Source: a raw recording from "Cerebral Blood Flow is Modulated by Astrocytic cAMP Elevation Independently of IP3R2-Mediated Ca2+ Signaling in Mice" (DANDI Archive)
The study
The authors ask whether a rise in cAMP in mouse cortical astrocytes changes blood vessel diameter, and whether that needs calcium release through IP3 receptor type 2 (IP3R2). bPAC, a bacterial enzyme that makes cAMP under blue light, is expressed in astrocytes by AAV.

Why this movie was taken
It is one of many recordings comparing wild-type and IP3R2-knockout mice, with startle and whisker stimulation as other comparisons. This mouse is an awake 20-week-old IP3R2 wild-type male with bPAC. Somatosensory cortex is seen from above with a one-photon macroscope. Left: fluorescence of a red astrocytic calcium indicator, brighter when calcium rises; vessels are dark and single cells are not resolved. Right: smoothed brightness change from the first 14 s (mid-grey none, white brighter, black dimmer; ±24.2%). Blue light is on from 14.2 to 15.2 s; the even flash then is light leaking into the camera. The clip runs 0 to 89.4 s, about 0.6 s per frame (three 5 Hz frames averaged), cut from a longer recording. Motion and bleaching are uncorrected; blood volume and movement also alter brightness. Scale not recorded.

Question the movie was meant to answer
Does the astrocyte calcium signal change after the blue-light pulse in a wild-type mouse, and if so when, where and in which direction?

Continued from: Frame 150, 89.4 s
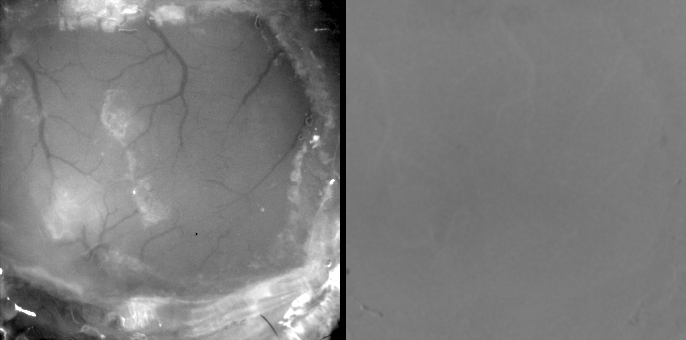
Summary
Astrocytes across this awake mouse's somatosensory cortex report pooled calcium through the indicator, while bPAC lets blue light raise their cAMP without a receptor. A brief early fall, strongest where the later response was strong, was probably the tail of a spontaneous event; the signal then stayed within about 1.5% of baseline until the pulse, with no wave or hotspot. Light leak masked the cells at 14.4 s. By 15.6 s, with the leak gone, astrocyte calcium had apparently risen across the cortex, strongest around the lower-left core. It peaked near 16.2–16.8 s, at over 24% there and about 10% on the far side, fell quickly through 19.2 s, then drained slowly, regaining baseline over most of the cortex between about 52 and 59 s. A small rebound at 22.8 s and a larger event at 36–39 s (about 4%) interrupted this tail. The light response and the larger event swelled and subsided in place, without a travelling front, suggesting many astrocytes acted together. The signal ended 1–3% below baseline, partly through bleaching or light drift. The main vessels absorbed about 20% more light at 18.0 s and about 10% less in brief episodes after 65 s, with width changes of only a few percent. cAMP production, release from stores and clearance are inferred; only brightness was measured.

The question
Yes: the signal rises after the pulse, across the cortex, most around the lower-left core and least on the far side. The movie answers when, where and in which direction fairly clearly, but attribution to astrocyte calcium or cAMP only partly. The baseline (2.4–13.8 s), the post-leak rise (15.6 s), growth at 16.2 s and decline (17.4–24.0 s) are the key frames. Growth after light-off argues against simple leak, and against direct blue-light brightening, which in R-GECO1 fades with a half-life under a second (PMC3586699). Onset is hidden by the leak, and peak size by the +24.2% limit. Startle and blood volume remain possible contributors. This recording alone cannot test IP3R2 dependence. In other recordings the same mouse again responded (a cortical median near 30%), two other wild-type mice reached about 10%, and one knockout mouse still rose, with a similar time to peak, by about 4%. Expression, age and sex are not matched, so this hints that IP3R2 enlarges the signal without showing that it is required.

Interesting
1. A second broad rise at 36–39 s shared the light response's gradient. It could be arousal-driven noradrenergic calcium, perhaps amplified by lingering cAMP; this mouse's other pulse recording also shows repeated rises after light, at different delays. The event is fairly certain, its cause is not. Record pupil and movement, compare unstimulated periods, and block α1-adrenoceptors.

2. The lower-left core gained less than its flanks (19.2 s), dipped below baseline by 59.4 s, then nearly matched its surroundings by 82.2 s. Temporary store depletion or calcium undershoot is possible. The dip is clear, but a calcium cause is uncertain, given local blood, focus and static fluorescence. Image single astrocytes there with two photons, using a calcium-insensitive reference and a store-calcium sensor.

3. Vessels absorbed more light around 18.0 s, after the tissue peak, and less at 66, 72 and 89.4 s, when tissue also brightened. Vascular blood probably rose after the pulse and fell in brief later episodes. Confidence is moderate: the brain did not move sideways, but tissue brightening and focus alter contrast, and widths changed by only a few percent. Measure diameter with a plasma dye, alongside haemoglobin reflectance.

